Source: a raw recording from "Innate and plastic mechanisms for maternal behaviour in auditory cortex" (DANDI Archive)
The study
Pups away from the nest emit ultrasonic distress calls, and virgin female mice can learn to retrieve them while co-housed with a mother and litter. The authors imaged calcium in auditory cortex neurons during tones, pup calls and tempo-morphed calls, to ask how much call sensitivity is innate and how experience and oxytocin shape it.

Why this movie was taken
It is one of many recordings made to compare cortical responses across animals and call types. This virgin (listed as C57BL/6) had heard slowed calls during co-housing while her oxytocin neurons were inhibited with halorhodopsin; imaging was 24 h after her first retrieval. Prototypical calls (commonest inter-syllable interval) were played during imaging; the session name lists 71b, j6a and 61f, but sound times are not stored. In vivo two-photon imaging, one grey panel: synapsin-driven GCaMP6f in neurons, brighter as calcium rises with firing. About 3.9 frames per s; 59.14 s excerpt (raw frames 136-369 of 1220). Three-frame running mean (0.8 s), 0.9 px smoothing, fixed contrast, enlarged 1.5-fold; no motion or bleaching correction. Scale unrecorded; the view may be rotated or mirrored. The excerpt was not chosen for content and may be uneventful.

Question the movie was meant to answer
Do neurons in this field change in brightness during the recording, which ones and when, and can such changes be told from noise or movement?

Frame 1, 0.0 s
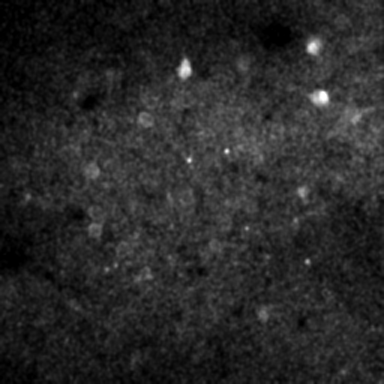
This is a patch of auditory cortex in a living mouse, where neurons receive sound information from the thalamus and from neighbouring cortical cells, with local inhibition normally keeping pyramidal cell firing sparse. When a neuron spikes, voltage-gated channels admit calcium, GCaMP6f binds it and brightens, and pumps and buffers then clear it. In other cortical recordings a brief burst gives a fast rise and a decay within about a second, so the 0.8 s averaging here will blunt short events. The experiment asks which cells pup calls recruit after this female's co-housing and retrieval experience; her oxytocin neurons were inhibited earlier, during co-housing.

Most labelled neurons now look near rest: a few somata show as faint rings, the indicator filling cytoplasm around a darker nucleus, within a dim haze of axons and dendrites. Three somata toward one edge are far brighter and look filled, one with a tapering process. They may be firing, but heavy expression with indicator in the nucleus, common in long-expressing cells, is an equally good explanation; one frame cannot decide. The tiny bright points are probably processes cut in cross-section or autofluorescent granules, and the dark gaps probably blood vessels. Transient brightening in one cell while its neighbours hold steady would indicate activity.

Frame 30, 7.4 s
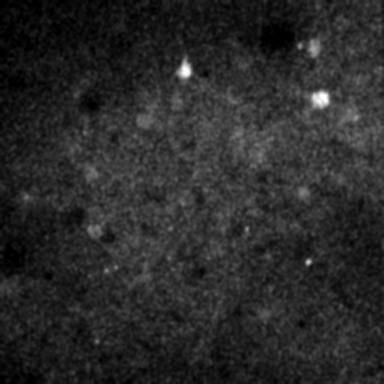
At least three neurons appear to change their calcium independently of the rest of the field. The tapering soma starts bright, halves over the first 3 s and stays dim until about 6.5 s, and the bright soma nearest the large vessel-like gap fades more slowly, over about 6 s. The brightest soma and the resting ringed cells stay nearly constant meanwhile, as expected if calcium were being cleared from two cells rather than the tissue moving. A faint soma near the far edge of the field brightens at about 2.6-3.6 s and is dim again by 4.9 s, a plausible brief bout of firing. None of these can be tied to a sound.

The tapering cell more than doubles in brightness between 6.4 and 7.2 s, probably a new burst. By 7.4 s the brightest soma changes outline and some ringed cells lose definition, so tissue movement may add a little, but the displacement is only a small fraction of a soma's width. The brightest cell's persistence favours heavy, nucleus-filling expression, though sustained firing remains possible. Two of the bright points vanish by 1.3 s, so my fixed-granule reading does not suit them; brief calcium in fine processes, movement or detector noise could explain them.

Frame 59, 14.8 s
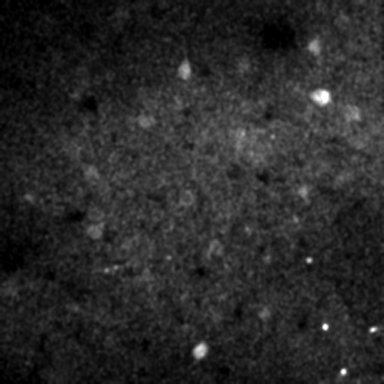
A neuron near one edge of the field, not visible above the haze until now, probably fires strongly between 13.6 and 14.8 s: its whole soma becomes bright. The brightest soma keeps its shape, the vessel-like gaps stay put and the resting ringed cells hold their brightness over that step, so local calcium entry fits better than movement. Three compact spots toward a corner of the field, several soma widths away, start to brighten at about the same time or slightly earlier and are still rising at 14.8 s. They are probably dendrites or axons cut in cross-section. Their shared timing suggests one parent cell or a common drive, but the frames show no connection to this neuron and no sound timing.

The tapering neuron fades gradually from 8.4 to about 11.3 s, then stays dim. This repeated decline makes its earlier rise more credible as activity, and its length suggests firing that tapered off rather than one brief burst. A soma at the opposite edge brightens over 9.5-10.2 s and dims over the next second, another plausible bout. Two spots in the central haze peak at about 11-12 s and weaken by 13.6 s, perhaps brief calcium in fine processes. The brightest neuron remains persistently bright.

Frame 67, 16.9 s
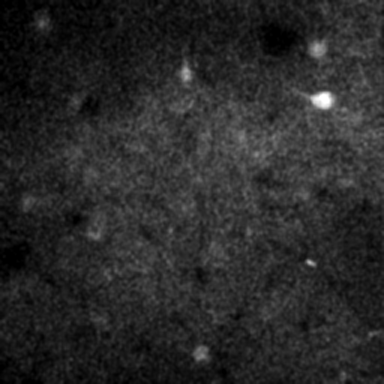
Two neurons probably show calcium rising or clearing before the tissue moves. The cell that lit up at 13.6-14.8 s dims from about 15.1 to 15.9 s, then shows a ring at 16.1-16.6 s, as expected if calcium is being pumped out and buffered. A second neuron some distance along the same side of the field, barely visible at 15.1 s, appears as a bright ring around its dark nucleus at 15.6-15.9 s and fades by 16.6 s, plausibly a brief bout of firing. The other somata hold their outlines and brightness at its peak.

The three compact spots start to fade from about 15.3 s, and two of them have lost about half of their signal or more by 16.1 s, while the tissue is still almost stationary. Calcium clearing from active processes therefore explains them better than depth drift, although movement may hide the last of their signal.

By 16.9 s movement dominates: the brightest neuron reveals a long process, a soma appears in a far corner, ringed cells blur to about half their usual brightness, and several cells shift the same way. Dimming from then on cannot be read as silence. One lasting spot becomes a short streak, as an obliquely cut process would when the plane changes.

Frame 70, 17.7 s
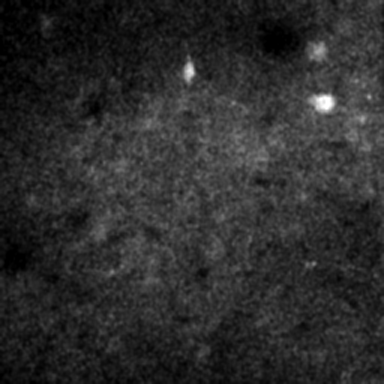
The tissue is still changing depth, so different parts of the same cells now lie in the imaging plane, and no clear new bout of firing stands out. The resting ringed cells remain at about half their usual brightness. The brightest neuron loses its long process by 17.2 s and keeps only a stub by 17.7 s, while its soma stays bright. That fits a neurite leaving the plane better than calcium clearing from it. The corner soma and another near the opposite edge fade together over the same 0.8 s, and the lasting streak breaks into two faint points, as an obliquely cut process could.

The tapering neuron brightens from 17.2 to 17.4 s and then holds, but its outline narrows and sharpens as it does so. Firing could contribute, but the plane probably now crosses it at a different level. This differs from its rise at 7.4 s and the slow fades around it, when the tissue barely moved and the resting cells stayed steady, so those remain better explained by calcium.

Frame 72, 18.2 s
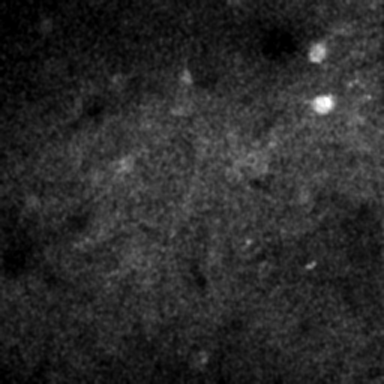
Tissue movement still accounts for most of what changes here, and no neuron gives a convincing new calcium rise. The tapering neuron holds much of its brightness at 17.9 s, then by 18.2 s shrinks to a dim, displaced wedge. Calcium clearance could contribute, but a cell that only lost calcium should keep its outline, so most of its soma has probably left the imaging plane. Depth movement can therefore dim this cell strongly. Here, though, the resting ringed cells dim with it, which they did not do during its earlier fades.

Over the same half second, the bright soma nearest the large vessel-like gap gains a crisp, round border, and the brightest neuron becomes rounder, its stub reduced to a thin thread. The two faint points rejoin into a short streak, as expected if the plane is again crossing one oblique process. A faint small ring and a spot in the surrounding neuropil also emerge, but with so much shifting together they cannot be counted as firing.

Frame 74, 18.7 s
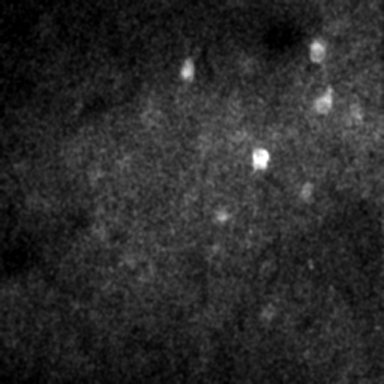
A neuron in the middle of the field, hidden in haze at 18.2 s, becomes the brightest cell here within half a second, but tissue movement is at least as likely a cause as firing. Its soma is partly lit at 18.4 s and filled at 18.7 s, with a short process stub. A strong burst could load GCaMP6f with calcium this fast, yet a heavily expressing cell carried into the plane would look the same. The faint ring seen there earlier may have been its edge.

Its neighbours favour movement. The brightest neuron until now dims while its thin thread disappears and a stout process appears on another side, the tapering neuron brightens as its outline broadens, two other compact profiles emerge, and the oblique streak nearly vanishes. Calcium alone would not redraw so many outlines together. Firing would be more convincing if the new cell faded while its outline and its neighbours held steady.

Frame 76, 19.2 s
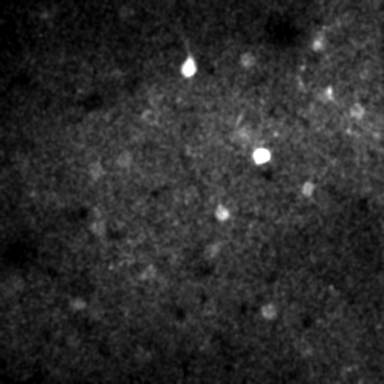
The cortex has largely swung back toward its usual depth, although displaced sideways: most resting ringed neurons regain nearly their normal brightness by 19.2 s. Against that recovered background, two cells stand far above their earlier levels and have probably fired. The tapering neuron swells from a dim wedge into a filled teardrop with a thin neurite, brighter than at any time before, so return of its soma to the plane alone is unlikely to be the whole explanation. The mid-field neuron fills further by 18.9 s and loses its stub by 19.2 s; before the movement, at a similar depth, it could not be told from haze. A soma further into the field also lights up at 18.7-19.2 s, from near invisibility.

The return is incomplete. The earlier bright pair shrink to small spots, one of them where that cell's stout process had been, and beaded fragments of neurites appear, so part of the field still lies at a different level or is tilted. The brightest two cells saturate the display and both change outline, so firing and movement cannot be fully separated within this half second. Fading in place as the tissue settles would favour calcium.

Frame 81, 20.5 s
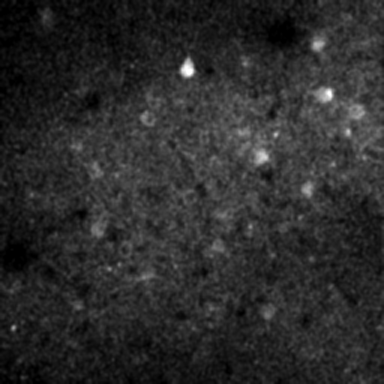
The mid-field neuron is probably clearing calcium after a burst. Its soma fades steadily from 19.2 to 20.5 s without moving, ending as a patchy, much dimmer profile beside the same small dark gap. A soma further into the field fades in parallel, passing through a faint ring-like stage before almost merging with the haze. Pumping and buffering of calcium could produce declines of this speed, so my leaning toward movement for the mid-field cell's sudden appearance was too strong.

The resting ringed cells hold steady through these fades, which supports clearance. The test is still only partly met, because the tissue has not fully resettled. One of the earlier bright pair broadens from a spot into a soma, while a ringed cell elsewhere sharpens around its dark nucleus, so a tilted or returning plane could add to the dimming. The teardrop neuron, the same cell as the earlier tapering one, loses its thin neurite, narrows slightly and dims by about a fifth from its peak while staying brighter than before the movement. That suits slow clearance after firing, with heavy expression also possible. Nothing here links either decline to a call.

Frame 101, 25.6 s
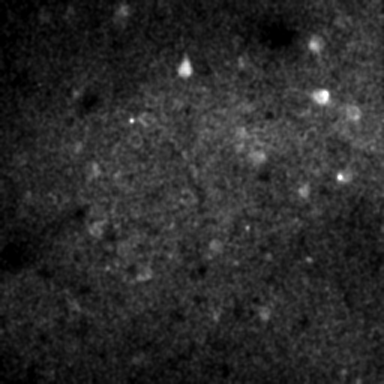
The mid-field neuron very probably fires again, in the clearest calcium event so far. Its soma jumps from a dim, patchy profile at 20.5 s to saturated by 21.2 s, stays there at 22.3 s with short neurites visible, then fades through 23.0 and 23.8 s to a faint profile by 24.8 s. It stays beside the same small dark gap while the teardrop cell, the nearby bright soma and the dimmer soma past the gap change little. A depth shift would be unlikely to light this cell alone twice, so I was wrong to rate movement as equally likely at its first appearance. The roughly 2 s fade suggests a burst train tapering off, with calcium pumped out as spiking slows; no call can be assigned.

Compact points beside a ringed cell (from 23.8 s) and against a faint soma (at 22.3 and 25.6 s) could be active neurites or oblique cuts. A soma near the field's edge emerges at 23.0-23.8 s, from either activity or residual drift.

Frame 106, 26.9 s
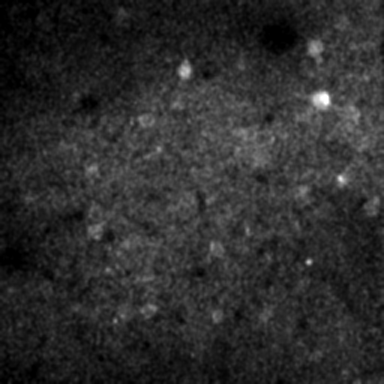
The cortex shifts again, but only slightly: by 26.9 s the cells have moved the same way by roughly a tenth of a soma's width, and the resting ringed neurons on average keep nearly their usual brightness. From about 26.4 s the teardrop cell dims and narrows, the large vessel-like gap widens and a slit-like one darkens, so a small local change in depth is likely. The teardrop's dimming is therefore not clean evidence of falling calcium. Over the same half second two ringed somata come into view on the far side of the field and another appears at one edge. They may be resting cells entering the plane, but with most of their neighbours unchanged, firing in one or more of them is also plausible; one frame group cannot decide.

The mid-field neuron holds its faint profile until 26.4 s, then merges with the haze. This continues the smooth decline that began after its burst, so the last of its calcium is probably clearing, with loss of focus a possible contributor.

The compact point beside the ringed cell fades by 26.1 s, before most of this shift, while that soma persists. Brief calcium in a neurite is plausible, although a process this thin would also leave the plane first.

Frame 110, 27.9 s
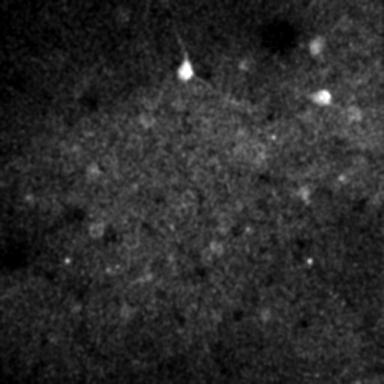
The teardrop neuron regains its place in the imaging plane and probably fires as well. From 27.1 to 27.9 s its soma fills to saturation while a thin process extends from its tapered pole and a second, finer one emerges from its base and runs into the neuropil. Return of the plane explains part of this, since the ringed somata on the far side fade and the brightest neuron changes from round to tapered over the same 0.8 s. Yet the teardrop overshoots its brightness before the shift by about a third, while the resting ringed cells stay at their usual level, so calcium entering soma and neurites together fits the excess. Its two opposed processes are compatible with a pyramidal cell, though one plane cannot establish that.

The compact profile beyond the brightest neuron dims further between 27.1 and 27.4 s, continuing a decline that began near 25.8 s, before the shift. Calcium clearance therefore fits its fade, perhaps sharpened by movement as a neighbouring soma becomes clearer. Two isolated points appear, at 27.4 and 27.6 s, and persist; they are probably neurites, with either local calcium or a change of plane bringing them out. The mid-field haze shows no clear renewed burst.

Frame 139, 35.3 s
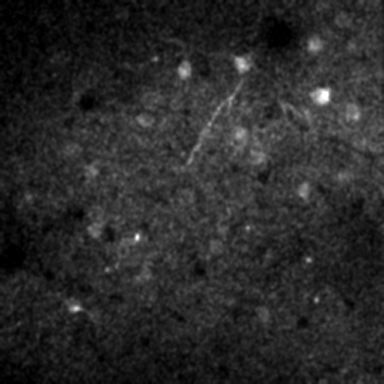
Several neurons probably fire at different times, with calcium filling dendrites as well as somata; the tissue stays nearly still throughout. At 28.3-28.9 s beaded neurites light up briefly across the central neuropil and fade within about half a second, plausibly dendrites or axons active together. The clearest case is a multipolar cell near the field's edge: it is hidden at 32.8 s, has four radiating processes lit at 34.1 s, and by 35.3 s its processes have largely faded while its small body remains bright. The brightest neuron, vessel-like gap and resting ringed cells hold steady, so a burst spread into the dendrites and cleared there first is the best reading.

From about 35.0 s a soma between the teardrop cell and the large gap lights up in line with a long, thin process, probably its dendrite. Other neurites appear with it, more consistent with shared activity than with movement.

A compact profile brightens at 29.2 and again at 32.5 s while the nearest steady soma changes little, suggesting repeated calcium entry. Another soma is bright at 29.2-30.5 s, then fades, with a smaller return near 33.2 s. The teardrop declines gradually until 34.1 s, shrinking only modestly in outline, so calcium clearance is now likelier than drift.

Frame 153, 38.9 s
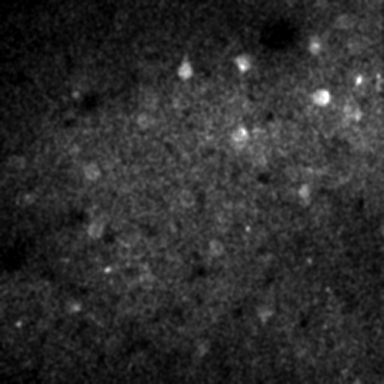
The soma next to the large vessel-like gap and its long process brighten together to a peak at 35.8 s, when the process reaches almost to the cell body. This strengthens the case that it is a dendrite filling with calcium during firing. The dendrite loses half its signal within about 0.5 s, is thin by 36.6 s and gone by 37.1 s, while the soma stays bright and dims only modestly. Branched neurites beside the brightest neuron rise and fall over almost the same interval. The tissue barely moves and resting ringed cells hold steady, so calcium clearance explains both better than depth movement. A high ratio of membrane to volume speeds calcium decay in spines relative to dendrites (PMC2034355), and the same geometry may favour thin dendrites over somata.

A second neuron, adjoining the mid-field cell, probably fires next. Its faint soma brightens in place between 37.6 and 38.6 s, with short neurites lit on either side; by 38.9 s the soma holds as a ring around a darker nucleus while those neurites fade. The mid-field soma just beyond stays dim. The teardrop also brightens and regains its process from 37.6 s without the resting cells changing, plausibly renewed firing. The multipolar cell's body stays bright without its dendrites. Two spots near the edge by 38.9 s remain ambiguous.

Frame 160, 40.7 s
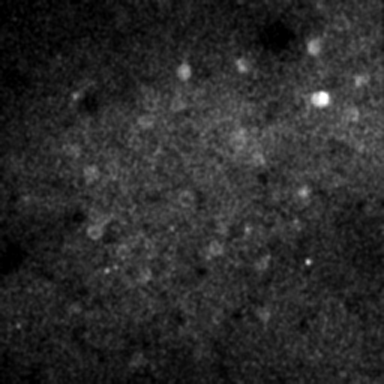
The neuron adjoining the mid-field cell is probably clearing calcium after its burst. Its ring dims steadily from 38.9 to 39.4 s, is faint by 39.9 s and is nearly lost in the haze by 40.7 s, while the brightest neuron stays saturated in place. That roughly 1-2 s decline fits pumping and buffering as spiking stops, and supports the earlier reading of firing. The soma next to the large vessel-like gap also fades steadily, by nearly half over this interval, the slower somatic clearance after its dendrite went dark. The multipolar cell's body fades too, reaching near rest several seconds after its dendrites did.

Drift is small here, a fraction of a soma's width, and resting ringed cells keep their brightness, so it limits these readings little. The mid-field soma becomes more distinct at 39.9 s, which could be the start of its own activity. A small ring on the far side, at the site of one of the somata seen near 26.9 s, appears at 39.1-39.6 s and is gone by 40.4 s; brief firing now fits better than a passing section. One isolated point brightens by 39.9 s and persists, either a neurite crossing the slightly shifted plane or local calcium.

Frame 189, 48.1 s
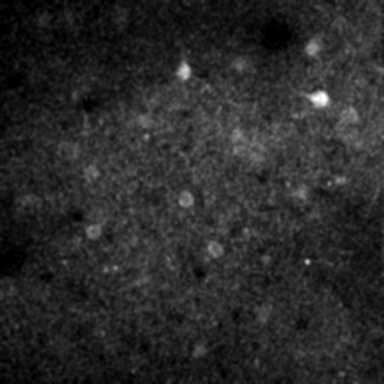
A ringed neuron near the middle of the field very probably fires a strong burst, one of the clearest events so far. Its cytoplasm is faint through 44.5 s, brighter at 45.6 s and saturated around a dark nucleus at 46.9 s, then back to a dim profile by 48.1 s. It stays in place while the ringed soma nearest it and the brightest neuron barely change, and clearance within about 1.2 s fits a short spike train. By 48.1 s its nucleus no longer looks dark, possibly because the plane now grazes the soma.

Two adjacent somata fire in turn before this. The mid-field neuron, beside the small dark gap, peaks at about 41.4 and 42.7 s and fades to a ring by 45.6 s, while its neighbour, the cell active near 38.6 s, brightens at 44.5-45.8 s and fades by 46.9 s. This staggering argues against one shared depth shift, although linked firing is not shown.

Two corner somata brighten together over about a second to 43.3 s and fade over the next 3 s while resting ringed cells hold steady; shared firing fits better than drift. The edge neuron active at 14 s lights up again, more weakly, at 47.0-47.6 s. The brightest neuron regains a process by 46.9-48.1 s, so slight drift remains.

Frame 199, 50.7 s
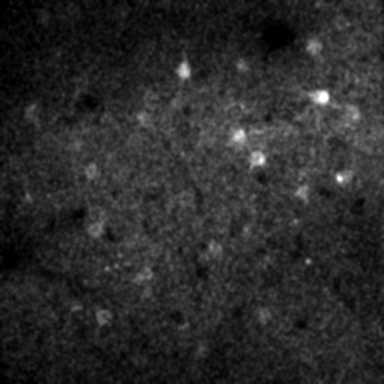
The mid-field neuron and its neighbour very probably fire again, this time in the reverse order. The neighbour emerges from the haze at 49.4 s, is bright by 49.9 s with a short process lit beside it, and holds to 50.7 s. The mid-field neuron stays diffuse until 50.2 s, then by 50.7 s shows bright cytoplasm and a small stub next to the same small dark gap. Its late, rapid rise while the neighbour and brightest neuron change little fits calcium entry during a burst. Both orders now having been seen, any fixed sequence between them looks unlikely; shared input or independent firing remain possible.

The compact profile beside a steadier, dimmer soma brightens from 49.4 to 50.2 s and stays bright, perhaps repeated calcium entry into a neurite.

A ringed neuron near the edge, the one that flashed at 15.6-15.9 s, brightens again from 49.8 s to a peak at 50.4 s, while resting ringed cells keep their brightness. Renewed firing therefore fits it better than drift. The neuron that burst at 46.9 s continues to fade, as expected while its remaining calcium clears; the ringed soma nearest it dims only slightly.

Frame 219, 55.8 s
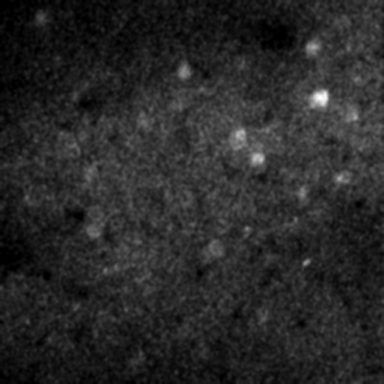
Three adjoining neurons probably fire in this stretch. The neighbour and then the mid-field neuron finish one bout; the neighbour fades first, by 52.5 s. As they dim, a third soma, pressed between them and touching the mid-field cell, lights up sharply at 52.4 s as a ring around its dark nucleus, outshines both by 52.9 s and fades by 53.7 s. It flashes while the mid-field soma is still visible beside it and the tissue is almost still, so it is a separate neuron firing rather than a new section of the mid-field cell. I had been treating two abutting neurons as one.

The neighbour and mid-field neuron are both faint by 54.0 s, then rise together to a peak at about 54.8 s with short neurites lit nearby; by 55.8 s those neurites are nearly gone and the somata dimmer. The brightest neuron stays bright throughout. Near-simultaneous recruitment could reflect shared input, though sampling is too coarse to order the cells and no call can be assigned.

A corner soma brightens over 53.4-54.4 s without the other corner cell, favouring firing over drift. The compact profile dips and returns near 53.7 s, probably another bout. An isolated point becomes a streak by 55.8 s, when the tissue does nudge slightly. The teardrop dims slowly, probably clearing calcium.

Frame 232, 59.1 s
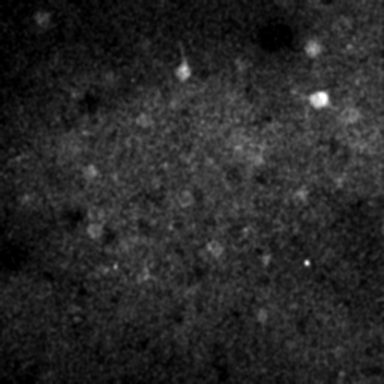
The mid-field neuron and its neighbour are probably clearing calcium together after their joint bout of firing. Both dim between 55.8 and 57.3 s, although the mid-field soma holds up slightly better at 56.8 s; by 58.6 s it is a faint ring around a darker nucleus, and by 59.1 s both are nearly lost in haze. The ring suggests its soma was still in the plane while cytoplasmic calcium fell. A decline over 2-3 s fits spiking that tapers off better than one brief burst.

Drift is slight, about a tenth of a soma's width, and the resting ringed cells dim only a little, so it adds at most modestly to the late fade. From 57.5 to 58.5 s the teardrop cell more than doubles in brightness as its thin process returns. That repeats its earlier pattern of quick rises and slower declines, which favours renewed firing over movement alone, although the brightest neuron also extends a fine neurite and a central ringed soma sharpens, so a small change of plane is not excluded. The isolated streak rounds into a point by 56.8 s, as an obliquely cut neurite could. The compact profile near the edge also weakens, probably as calcium clears after its last bout.

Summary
Auditory cortex neurons fire when thalamic and cortical input outweighs local inhibition. Spikes admit calcium, GCaMP6f reports it, and pumps and buffers then clear it. In this field most cells stayed faint, consistent with sparse firing, while a few probably fired in separate bouts. An edge cell lit up at 13.6-14.8 s and more weakly near 47.4 s. The mid-field neuron probably fired from about 18.4 s and very probably at 21.2-22.3 s, then cleared calcium by 24.8 s. Beaded neurites flashed at 28.3-28.9 s, a multipolar cell filled its dendrites near 34.1 s, and a soma with a long process peaked at 35.8 s. The mid-field neuron's neighbour fired at 38.6 s and about 45.8 s, the mid-field neuron at 41.4 and 42.7 s, and a ringed neuron burst at 46.9 s. Both neighbours fired again from 49.4 s and together near 54.8 s, with a third, abutting neuron flashing between those bouts at 52.9 s. The tapering (teardrop) neuron, one cell throughout, rose quickly and faded slowly several times. The brightest neuron stayed bright apart from a dip around the main movement, favouring heavy expression. Tissue moved strongly only at 16.6-19.2 s and then resettled over about 6 s; most resting ringed somata were visible again by 19.4 s. The shift at 26.4-27.9 s was small.

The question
Yes for several neurons. Whole somata change over several frames, which noise cannot easily explain, and resting ringed cells provide a check on movement: they fell to about half brightness at 16.9-18.4 s but otherwise stayed close to their usual level. The best cases are the mid-field neuron at 20.5-24.8 s, the ringed neuron at 45.6-48.1 s and the three adjoining neurons at 49.4-57 s: each changes in place while resting cells hold steady. The corner somata at 43.3 and 54.4 s, the compact profile and most of the teardrop's changes are probably activity too. Changes at 16.6-18.4 s mostly reflect depth movement, those at 18.4-19.2 s mix movement with probable firing, and those at 26.4-27.9 s may also mix the two. Some isolated points remain ambiguous. Without sound times, no response can be called call-driven, and one animal cannot show an effect of experience or oxytocin.

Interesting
1. The mid-field neuron and its neighbour were active repeatedly, in both orders and once nearly together, and a third neuron touching them fired between two of their bouts. They may share input or a cortical state. I am confident of repeated activity, but not of coupling. Faster imaging of separated cells, correlations across all 1220 frames with and without sound, and paired recordings would test it.

2. At 35.8-37.1 s a long process lost its signal while its soma stayed bright, and at 34.1 s a multipolar cell showed four dendrites that faded seconds before its body. Calcium may invade dendrites during bursts and clear faster there than in the soma. Confidence is moderate, since the tissue was nearly still; volumetric imaging with a calcium-insensitive second marker would test it.

3. A compact profile brightened repeatedly, most strongly near 25.8, 29.6, 32.6, 43.5, 50.4 and 53.7 s, beside a soma that held steady. It could be an active axon or dendrite, or part of the dim soma it abuts. I am fairly confident that it is active because its rises are fast, its falls slower and resting cells did not follow them, but its identity is unknown. Sparse labelling, tracing and fast depth stacks could identify it.

